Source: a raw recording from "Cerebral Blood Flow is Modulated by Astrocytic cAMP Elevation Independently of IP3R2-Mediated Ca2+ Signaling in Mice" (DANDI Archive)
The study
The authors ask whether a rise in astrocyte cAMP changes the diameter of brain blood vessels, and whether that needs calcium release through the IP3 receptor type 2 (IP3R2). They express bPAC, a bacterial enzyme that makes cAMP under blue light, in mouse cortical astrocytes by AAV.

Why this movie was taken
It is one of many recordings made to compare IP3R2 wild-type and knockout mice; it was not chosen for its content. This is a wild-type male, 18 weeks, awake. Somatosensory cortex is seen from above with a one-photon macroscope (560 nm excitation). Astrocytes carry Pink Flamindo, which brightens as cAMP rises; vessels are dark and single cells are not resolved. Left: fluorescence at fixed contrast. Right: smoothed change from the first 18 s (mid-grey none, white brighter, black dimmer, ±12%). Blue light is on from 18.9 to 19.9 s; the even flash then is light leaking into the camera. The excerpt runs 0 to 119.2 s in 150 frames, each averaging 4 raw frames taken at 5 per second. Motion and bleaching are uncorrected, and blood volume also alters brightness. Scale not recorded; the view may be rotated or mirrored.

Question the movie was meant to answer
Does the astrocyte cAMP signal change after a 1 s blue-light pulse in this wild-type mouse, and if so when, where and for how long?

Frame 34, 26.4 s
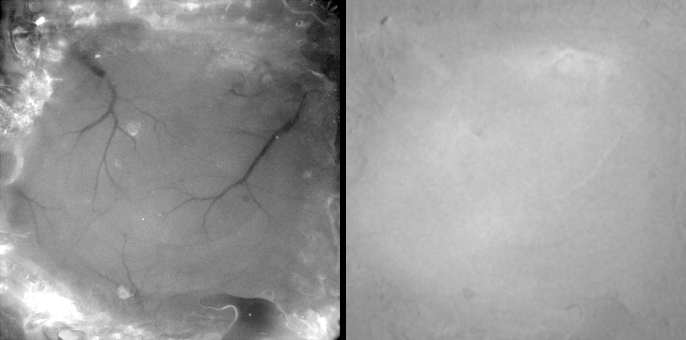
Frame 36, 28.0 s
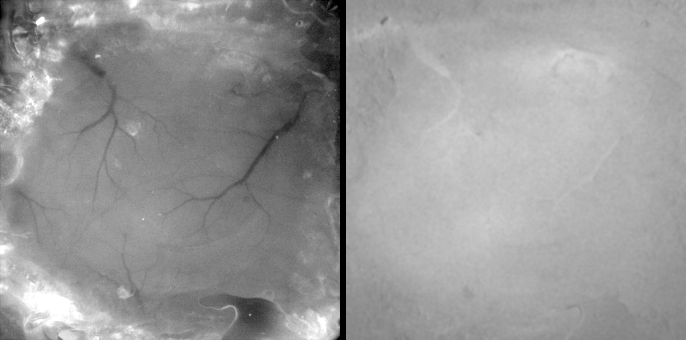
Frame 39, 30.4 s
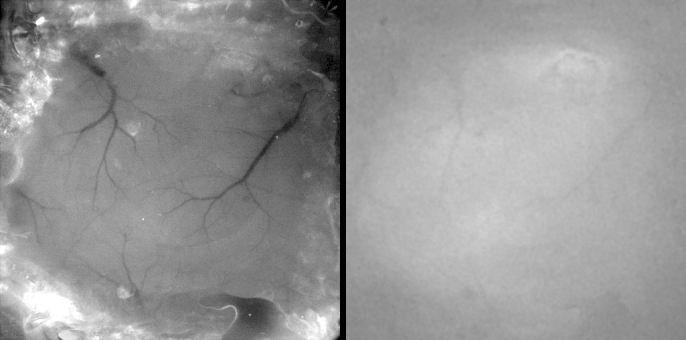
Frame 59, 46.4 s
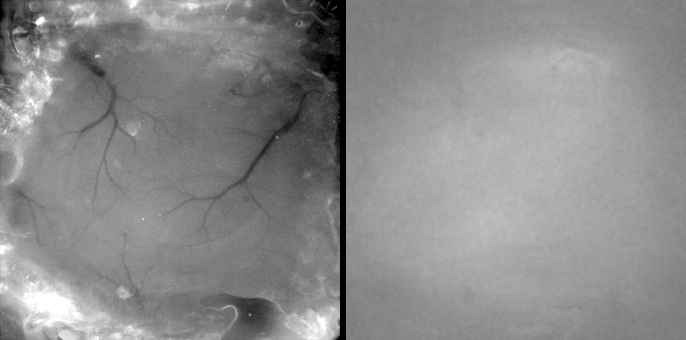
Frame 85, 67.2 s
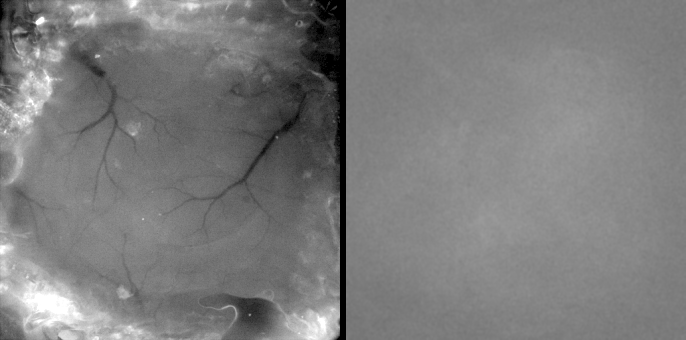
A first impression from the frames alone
The dark trace is stronger in the left-hand tree, although the right-hand vessel is at least as dark in the raw image. Seen: from about 36.8 to 47.2 s the left-hand trunk and branches form a clear dark line on the change map, while the right-hand vessel is faint. The line deepens as tissue Pink Flamindo is already falling, and is nearly lost at 46.4 s before returning. Inference: if the line were only sensor-free blood showing a smaller fractional rise than the tissue, it should scale with the local tissue signal. The prominent right-hand vessel should then show it at least as well, particularly since the right-hand tissue keeps its signal longer. The mismatch would fit delayed dilation or slow vasomotion limited to one vessel type, for example if the left tree is arterial and the right venous. Vessel identity is not known here, and the local rise is weaker near the right margin.

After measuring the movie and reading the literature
Left vessel tree darkens more after cAMP pulse
After a light pulse raised astrocyte cAMP, all three measured left-hand vessel segments in this recording darkened more against nearby tissue than the right-hand vessel, but unequal darkening of neighbouring vessels turned up in all four mice examined, and whether the left vessels really widened could not be established.

Tests that the dilation reading needs and that could not be run: vessel type, calibre from raw 5 Hz profiles across all trials, and a light-only control. The calibre test possible here was not specific.

The asymmetry itself is seen. At 36.8-44 s the left trunk, branch and down-branch were 0.68, 0.78 and 0.48% darker than local background, against 0.29-0.37% for the right vessel, whose raw dip is at least as deep. All 9 of 9 left-right pairs exceed the range outside the response, and 300 placebo lines in vessel-free tissue never came below -0.23. One cruder measure brings a right branch into the left range.

The timing is not a property of the left tree. Both trees share a slow fluctuation with r about 0.9 and brighten around 25-29 s, so the dark trace emerges late in both: 5 of 5 segments are deepest near 40 s, and both trees lose the trace near 46 s. In another recording of the same animal the left trunk and down-branch were deepest at 29 s.

The passive argument fails only in its strict form. Vessels may differ in depth, overlying sensor and background, so their passive traces need not be equal; they must follow local tissue. That explains 68% of the down-branch excess but only 19-26% in trunk and left branch, with residuals just past the null. Passive contrast alone is therefore incomplete there.

Did the left vessels dilate? The trunk reads 6.3% wider and the left branch 4.1%, and a simulated passive movie shows no widening. But 12 of 34 vessel traces across six recordings leave their null, 10 up and 2 down, right vessels among them, and the trunk gain in the same animal's other trial is 1.2%. The change is a third of a pixel in averaged, resized 8-bit frames. I treat it as a lead.

The left excess is seen in 4 of 6 recordings, but from 2 of 4 mice: the two knockout movies show the same field (correlation 0.99). In the other two mice, pairs of vessels also differ beyond the null, in either direction (6 of 20 and 11 of 20 ordered pairs). So vessels respond unequally in 4 of 4 mice, and nothing here shows that one vessel type is chosen. One knockout mouse cannot say whether IP3R2 matters.

The source paper could not be read; its title already claims a blood-flow effect. Nearest opened is PMC12119086, on vessel absorption altering fluorescence. I score this as a real, modest asymmetry, mostly of a known kind; its cause, and any link to cAMP, is untested.

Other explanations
1. Left-tree dilation or added blood, about 15%. The calibre test on raw 5 Hz data over all trials could not be run. For, at 36.8-44 s: width +6.3% (left trunk), +4.1% (left branch), above null maxima 4.0 and 2.7; FWHM over 29.6-54 s +5.9% and +3.8% against +0.7% and -0.6% on the right; depth and width rise together, unlike blur. Against: the width test is not specific: 12 of 34 vessel traces leave their null (10 up, 2 down), including a right branch here (+1.0, at its limit) and a right vessel in knockout 293 (+2.9); 278 trunk FWHM is +1.2%, width within null; the change is about 0.3 px.
2. Left arterial, right venous, about 7%. No arterial marker or flow direction is available, so the test could not be run. Against: spontaneous events brighten both trees (gain 0.65-1.18); suggestive only.
3. One passive fraction for all vessels, about 3%: came out against (left-right ratio; D/T of trunk -2.8 to -9.7%).
4. Motion or focus as the main cause, about 5%: shift small, blur has the wrong sign, placebo lines flat. Behaviour-linked events do shape the traces.
5. Light-driven dilation without cAMP (known in naive mice), about 5%: no light-only control here. The remaining 0-5% is other causes.

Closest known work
Nearest opened: PMC12119086 (in part): vessel dilation and oxygenation alter fluorescence and are spatially heterogeneous (GFP). Left as new: only a description of unequal vessel contrast during an astrocyte cAMP rise. PMC10487464 (in part): awake mice, thinned skull, astrocyte Gq optogenetics with a plasma label; no noticeable arteriole diameter change; calcium pathway, not cAMP. PMC11931294 (in part): locomotion lowers haemoglobin in draining and meningeal veins, a possible analogue of the shared bright events. PMC5290324 (in part): light alone dilates arterioles. PMC11177117 (in part): haemoglobin absorption modulates wide-field fluorescence. PMC5544736 (in part): Pink Flamindo in astrocytes in vivo; no vessel contrast in the passages read.

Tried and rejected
Motion, blur and chance dips in the background (placebo) as the cause. First registration run failed on a library argument, redone in a check. Lag of C on T: best lags about 10 s in both trees here, inconsistent elsewhere. Counting the knockouts as two mice: rejected. The null from outside the response proved too lenient to show a left-specific cause. Low vessel width too noisy. Processing limits: averaging 4 frames (0.8 s) blurs fast vasomotion and pulsation; 8-bit gamma coding and resizing from 512 to 340 px limit widths near 0.3 px; the smoothed ratio map makes passive contrast look like a vessel event; the excerpt (raw frames 231-830 of 1600) limits the baseline to 18 s. These would hardly create a left-right difference, which a placebo does not show, but could distort widths and small residuals. Camera offset unknown.

